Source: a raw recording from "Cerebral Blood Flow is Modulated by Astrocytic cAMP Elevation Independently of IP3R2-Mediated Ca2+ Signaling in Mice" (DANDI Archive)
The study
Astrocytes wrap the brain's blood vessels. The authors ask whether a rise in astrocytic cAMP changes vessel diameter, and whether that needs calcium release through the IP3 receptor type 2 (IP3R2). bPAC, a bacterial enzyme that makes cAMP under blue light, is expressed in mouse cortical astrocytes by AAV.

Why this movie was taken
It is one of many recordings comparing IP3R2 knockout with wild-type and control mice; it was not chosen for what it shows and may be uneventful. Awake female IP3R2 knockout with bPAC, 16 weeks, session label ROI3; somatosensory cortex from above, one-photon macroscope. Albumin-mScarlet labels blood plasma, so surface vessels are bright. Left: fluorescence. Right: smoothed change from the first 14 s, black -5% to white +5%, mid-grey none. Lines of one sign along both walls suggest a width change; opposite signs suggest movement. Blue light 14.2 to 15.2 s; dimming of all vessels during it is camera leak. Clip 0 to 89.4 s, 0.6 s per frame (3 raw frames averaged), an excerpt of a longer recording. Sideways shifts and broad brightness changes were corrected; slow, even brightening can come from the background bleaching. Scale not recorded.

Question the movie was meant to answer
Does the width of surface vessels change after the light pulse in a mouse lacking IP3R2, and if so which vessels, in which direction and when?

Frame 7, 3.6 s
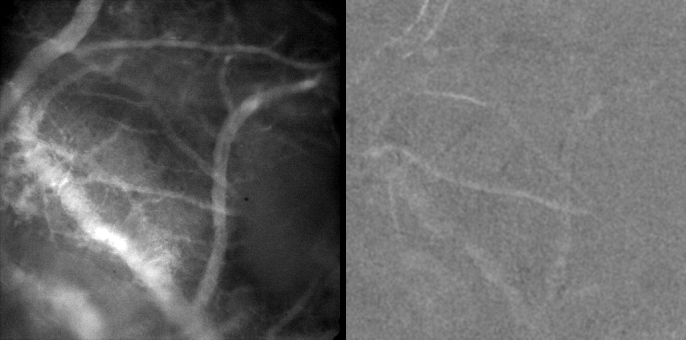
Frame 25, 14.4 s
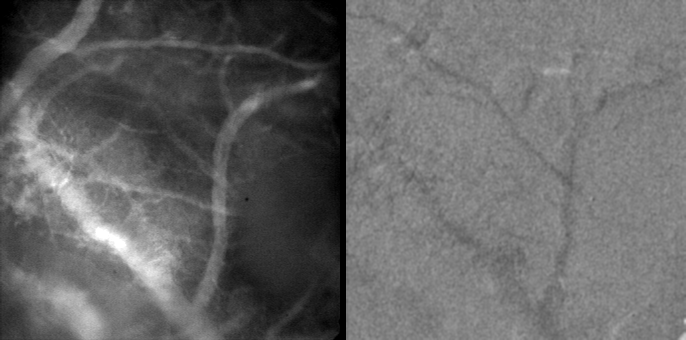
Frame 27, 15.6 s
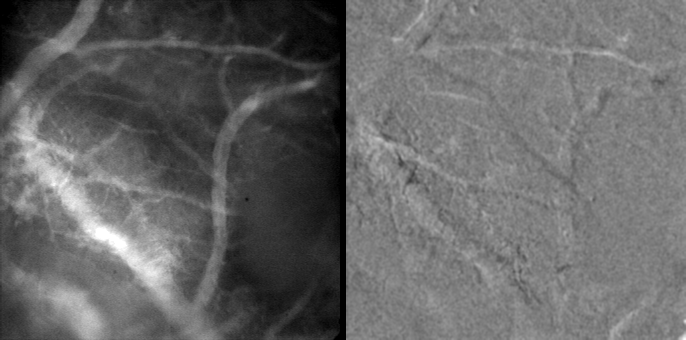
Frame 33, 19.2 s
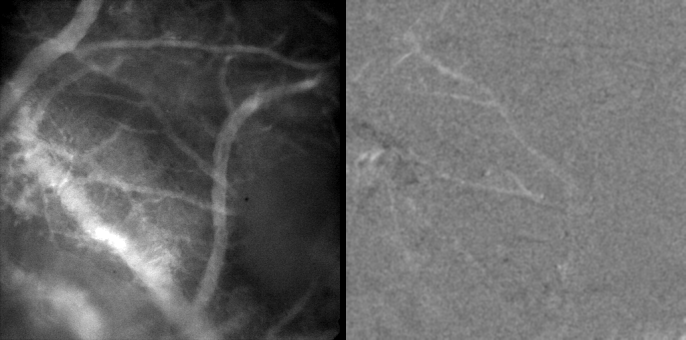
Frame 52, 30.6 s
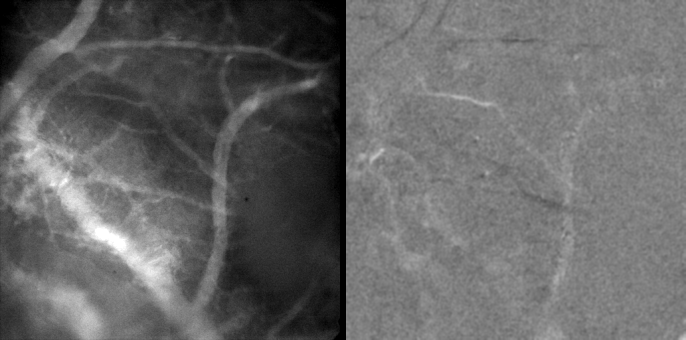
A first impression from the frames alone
The crossing branch seems to have two feeders that carry blood of different red-cell content and take turns dominating it. Frames: two routes join the crossing branch. An upper diagonal route from the loop at the vessel head is pale at 3.6, 84.0, 85.2 and 86.4 s and dark at 7.2 and 25.2 s. A lower arched route appears as a separate, mostly dark arc at 12.6, 22.8, 37.8, 61.2 and 63.6 s, and only its root stays dark at 66.0 to 67.2 s. The notes treat this as one lumen filling in turn. Knowledge: red cells divide unevenly at microvessel branch points, so converging microvessels can carry different haematocrit. Inference: content switches may reflect changing shares of two feeders rather than waves from one source. The upper feeder is pale around all three large arteriolar dilations.

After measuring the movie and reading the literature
Two small vessels feed one, each fluctuating separately
At two vessel junctions in one movie of one awake mouse, a small brain-surface vessel brightens and dims roughly as a fixed mixture of the flickers of two smaller vessels that appear to join it; whether they truly share one channel, and whether the flicker reflects red blood cells, was not tested.

The claim that remains rests on 2 of 2 junctions in one movie and 0 of 5 other movies. Three decisive tests could not be run on these files: optical sectioning, flow, and labelled red cells.

The first reader saw two routes entering a thin vessel that crosses the right-hand arteriole, and proposed that they carry different blood and take turns dominating it. The routes are there: an upper diagonal and a lower arc, about 13 px apart, meet and continue as one line, with residual motion under 0.2 px. The diagonal behaves as reported in 6 of 6 frames; the arc is clearly dark in 3 of 5, and its root in 0 of 2.

At 0.6 s resolution the shared vessel is better predicted by both routes than by either: R2 0.31, 0.11, and 0.59 together; cross-validated 0.34, 0.00 and 0.56. Random track pairs reach at most 0.18, against 0.46 for comparable feeder samples. Dropping flank subtraction weakens but keeps the result, at 0.35. The lower route's contribution lies about 1.3 px toward its own side, as unmixed streams would. The upper signal arrives later farther along. A second junction repeats the sum, cross-validated 0.82, without a side offset.

'Changing shares' is not supported: weights stay roughly steady and an interaction adds 0.01. Each feeder's own signal varies and the vessel adds them. Opposition between the feeders is modest (about -0.3) and survives flank controls, but at the second junction they rise together, +0.51. The upper feeder was pale at the three largest dilations, yet half of its six pale events have no large dilation.

Against my reading: the lower route alone predicts almost nothing; beyond 80 px only the upper signal gains delay; the fit weakens to 0.27 far along. A side branch may explain this, but so would two overlapping vessels that never join.

Could processing produce it? Camera projection could merge vessels at different depths; this is the main rival. Averaging three frames hides delays below 0.6 s and smoothing blurs neighbouring lines, but neither makes random tracks fit. The excerpt is 89 s of a longer recording, so rates and event counts are provisional.

Mixing as a flow-weighted sum is existing theory (PMC9270315), and uneven cortical haematocrit is known (PMC6750893). I found no printed trace-level example in brain surface vessels, but my search was limited and the source paper could not be opened. This looks like an ordinary mechanism, visible in one field.

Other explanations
1. Two vessels in parallel or at different depth that never join, blurred together: about 20%. For: 1.3 px offset, different far delays. Against: one visible line, similar lags up to 70 px (A 0.4-0.5, B 0.2-0.4, B intervals wide). Untested without sectioning.
2. One lumen filling in turn from one source: about 4%. Against: A alone 0.34, both 0.56, A and B opposed in every version.
3. Motion, focus, processing or flank-subtraction artefact: about 5%. Against: shifts at most 0.18 px, gain after nuisance regressors, random tracks max 0.18, no-flank version. For: sharpness correlates 0.49 with A and nuisance alone gives 0.21, though A's own brightening enters that measure.
4. Light or IP3R2 effect: about 3%. Present before the pulse; flicker in wild type.
Separate question, what the brightness is: width or volume change, not content, is about 25% likely; walls are unresolved. The growing delay of A favours content.

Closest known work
Nearest: PMC9270315 (opened), theory of flow and haematocrit oscillations; its equation 12 states that a converging vessel's haematocrit is the flow-weighted sum of its feeders. Same: the mixing rule. Differs: a model whose oscillations come from changing flow and skimming; no brain imaging. Left as new: only traces from two junctions in one mouse that fit the rule. PMC4735796 (opened): simulated red cells at converging bifurcations, two streams merging with a cell-poor region at the tip; simulation only. PMC6750893 (opened): mouse cortex in vivo and simulated; red-cell partitioning makes haematocrit heterogeneous, convergent feeders differ in velocity, temporal fluctuations are called poorly known; capillaries, time averages. PMC6277127 (opened): modelled uneven haematocrit reaching pial veins. PMC5622169 (opened): flow oscillations in rat pial venules; no confluence test in the passages read. PMC10487464 (opened): related astrocyte study; the passage read concerns labelling.

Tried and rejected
Single source. Motion or focus drift. Flank subtraction as cause of the opposition: r -0.32 without it. A distant crossing vessel as common driver: correlates 0.50 with B, adds 0.01 to R2. Changing weights and AxB interaction: no useful gain. Dilation as the general cause of pale A: 3 of 6 events only. Alternation as a general rule: feeders at junction two correlate +0.51. Side-by-side streaming as a general rule: no offset at junction two. Replication in 428 not obtained. First shift script failed, redone; one search refused for budget.

